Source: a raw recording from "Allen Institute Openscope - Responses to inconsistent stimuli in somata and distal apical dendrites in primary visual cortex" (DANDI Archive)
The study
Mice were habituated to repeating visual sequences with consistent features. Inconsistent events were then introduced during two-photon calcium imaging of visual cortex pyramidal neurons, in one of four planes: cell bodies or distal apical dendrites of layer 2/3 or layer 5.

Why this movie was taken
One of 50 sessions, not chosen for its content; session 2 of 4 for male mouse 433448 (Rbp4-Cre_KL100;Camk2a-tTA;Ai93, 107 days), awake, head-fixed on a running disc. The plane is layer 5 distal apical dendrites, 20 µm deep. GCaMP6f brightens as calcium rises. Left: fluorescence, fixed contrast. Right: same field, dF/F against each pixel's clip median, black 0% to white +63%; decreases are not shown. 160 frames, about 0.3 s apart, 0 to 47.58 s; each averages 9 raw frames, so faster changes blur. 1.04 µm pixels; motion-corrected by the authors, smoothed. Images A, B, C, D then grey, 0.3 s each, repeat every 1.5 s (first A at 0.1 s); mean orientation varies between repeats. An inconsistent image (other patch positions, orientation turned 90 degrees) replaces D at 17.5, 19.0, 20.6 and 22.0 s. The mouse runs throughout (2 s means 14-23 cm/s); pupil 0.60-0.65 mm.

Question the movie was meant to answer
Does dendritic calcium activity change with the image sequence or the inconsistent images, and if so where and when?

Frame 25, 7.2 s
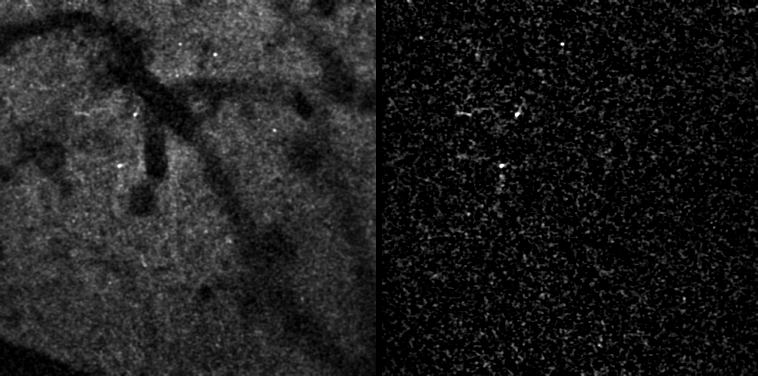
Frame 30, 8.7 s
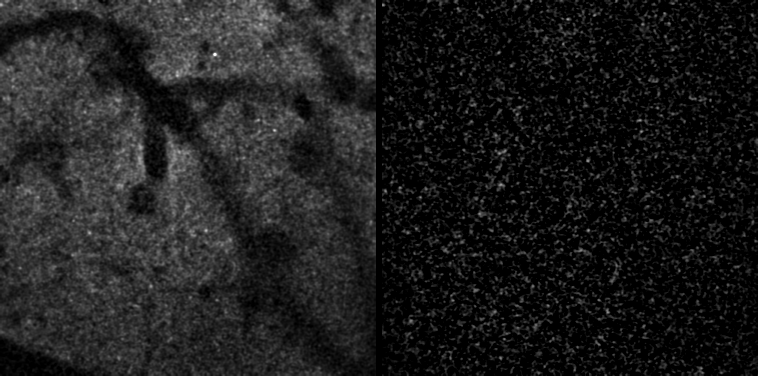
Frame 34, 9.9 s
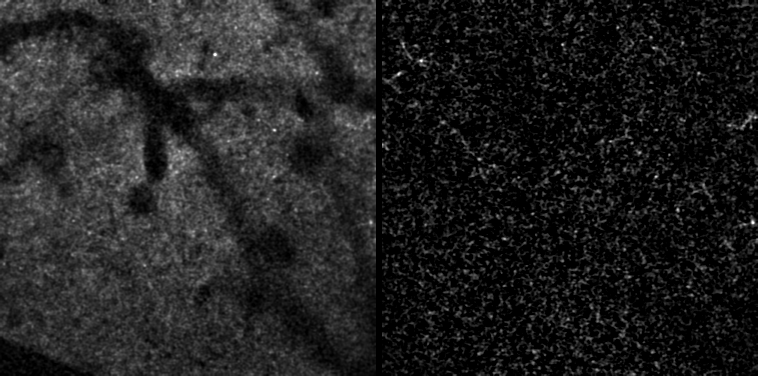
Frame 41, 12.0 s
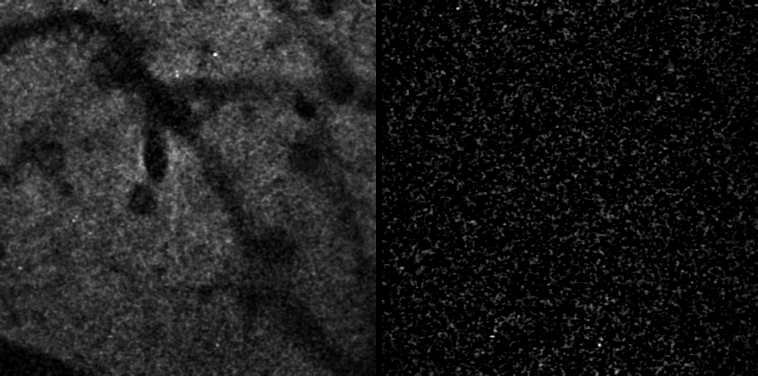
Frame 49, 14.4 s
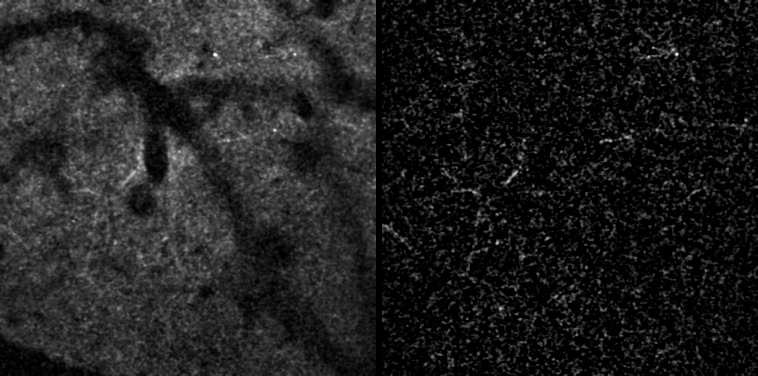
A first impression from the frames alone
A weak three-piece event at 7.2 s fits inside a much larger arbor event 33 s later. Seen: the upper punctum, the short branch to its left and the lower punctum at 7.2 s all fall on pieces of the arbor lit at 40.1-40.7 s. At 7.2 s the fork, the left stubs and the segment across the large vessel stay dark. Both events are seen in D. The small event therefore includes several separated pieces of the large one, not a single hotspot. Inference: one tuft may have graded states, such as a weak back-propagating spike or sub-tuft calcium entry versus a full dendritic spike. Two overlapping neurons could also explain it. Established: earlier sparse-label work finds layer 5 tuft events mostly shared across branches, so a real partial event would be informative.

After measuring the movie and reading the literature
A weak partial replay of one dendrite pattern
In one faint event at 7 s, the inner part of a branching pattern brightens clearly and the outer branches only slightly, whereas in one large event 33 s later all of it brightens together; the movie cannot show whether all the branches belong to one cell.

The test this claim needs most, showing that the lit pieces belong to one neuron, could not be run: the field is broadly labelled, in one plane, and only a 48 s excerpt is available. What follows is one weak event compared with one full event, in one arbor.

Seen: at 7.2 s six inner pieces of the later arbor brighten, not only the three described. The outer branches, described as dark, rise to 0.12 of their later amplitude, above spatial and temporal nulls; the inner pieces average 0.47. With the hottest spots removed, inner shaft is still about 0.35 and outer about 0.13, a difference of 7 sd for all 12 combinations of baseline and background filter. The event is therefore uneven, not a dim copy. The first rising frame of the full event is as dim and uniform (chi2 15 for 16 df, against 174 at 7.2 s).

Against this: the last decay frame of the full event is also uneven (chi2 50). Two puncta carry much of the contrast; they lead, exceed and outlast the shaft. They are the only blobs that a strict detector finds, so the 100% overlap with the arbor rests on two spots. A looser detector puts 8 of 18 blobs inside the arbor at f25-26. An even weaker rise at f8-9 looks closer to proportional. Lateral motion and brightness changes are excluded; axial motion has no independent check, and 9-frame averaging hides delays under 0.3 s.

Inferred: a weak, uneven event in one tuft with local hotspots (about 45%), two interleaved neurons coactive at 40 s (about 35%), or hotspots alone (about 15%). Inner and outer pieces follow the same course in the full event, but that is one coincidence. Indicator nonlinearity could exaggerate a modest calcium gradient. Spike type is untested.

Other movies do not decide it. The arbor was not convincingly found in two other sessions of this mouse. Small events lying mostly inside larger ones occur in all five other movies, eight in total, but nothing ties them to single cells, and one compared pair looks like two cells.

The dataset paper says its segments likely include independently active parts of the same neurons; the passages read neither test this nor show this event. Nearest is work on sparse, reconstructed V1 tufts: local events are rare, mostly small, and imitated by overlap and spines. A putative independent layer 5 branch event is shown in motor cortex. This is a single example of a known kind, identity unresolved.

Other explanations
1. Two neurons with interleaved tufts, one inner cell active at 7.2 s and both at 40 s. About 35%. For: inner and outer groups are spatially separate; coactive cells are common in these fields; other3 f22/f99 looks like such a case. Against: matched time course in the one full event, which at 0.3 s frames is a coarse test and n = 1; slight outer rise at 7.2 s.
2. Local spine, branch or axon hotspots at the two puncta as the whole explanation. About 15%; likely a contributor. For: puncta lead, exceed and outlast the shaft, and they are the only two blobs that the strict detector finds. Against: inner shaft outside them rises 0.35, about 13 sd.
3. Noise, motion, focus or processing. Under 5%. Lateral shift, brightness, baseline choice and background filter were tested and did not remove it. Axial motion has no independent test. Averaging 9 raw frames can hide a delay between pieces or merge two brief events within 0.3 s, so simultaneity is coarse; it should not create the inner-outer amplitude difference from a uniform event, but different piece kinetics within one bin could contribute. The 48 s excerpt limits the number of events.

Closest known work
PMC6974354 (opened, passages), nearest: awake mouse V1 layer 5 tufts, sparse label with reconstruction. Under 3% of transients were branch-specific, mostly the smallest; about 40% of somatic events attenuate before the tuft. Same: tissue, indicator family, local signals confined to small events. Differs: cell identity established there; it also warns that label overlap, spines in small ROIs and motion mimic local events. What is left as new here is one example of an uneven multi-branch weak event, without cell identity.
PMC6821494 (opened, passages): motor cortex, trunk reference for layer 5; branch-specific persistence and a putative independent branch event in a layer 5 tuft. Same kind of event; other area and task.
PMC13537764 (opened, passages): frontal cortex, dense label; says tuft signals could be global, hemi-tree or local branch, citing earlier hemi-tree work. Same ambiguity.
PMC8979587 (abstract excerpt only): some layer 2/3 branches lack back-propagating-spike calcium entry. Possible mechanism, other cell type.

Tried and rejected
Lateral motion and brightness: rejected. Uniform scaling: rejected at f25; f134 passes as uniform, f139 does not, so the control is imperfect. These control frames are time fractions of a large event in a 9-frame average: they validate the measurement, not the biophysics. Puncta alone: rejected as sole cause. Baseline and background-filter dependence: rejected. Different inner and outer kinetics in the big event: not found, one event only. Same arbor in other sessions: not found, planes differ slightly. Automated heterogeneity in other movies: large also in rise and decay frames where several cells overlap, so not used as evidence. The hand-picked '3 of 5 movies' in my first draft was replaced by the systematic count of a check, which is not specific to single tufts. Not available: session-wide ROI correlations, raw-rate traces, soma or trunk signal, depth reconstruction.

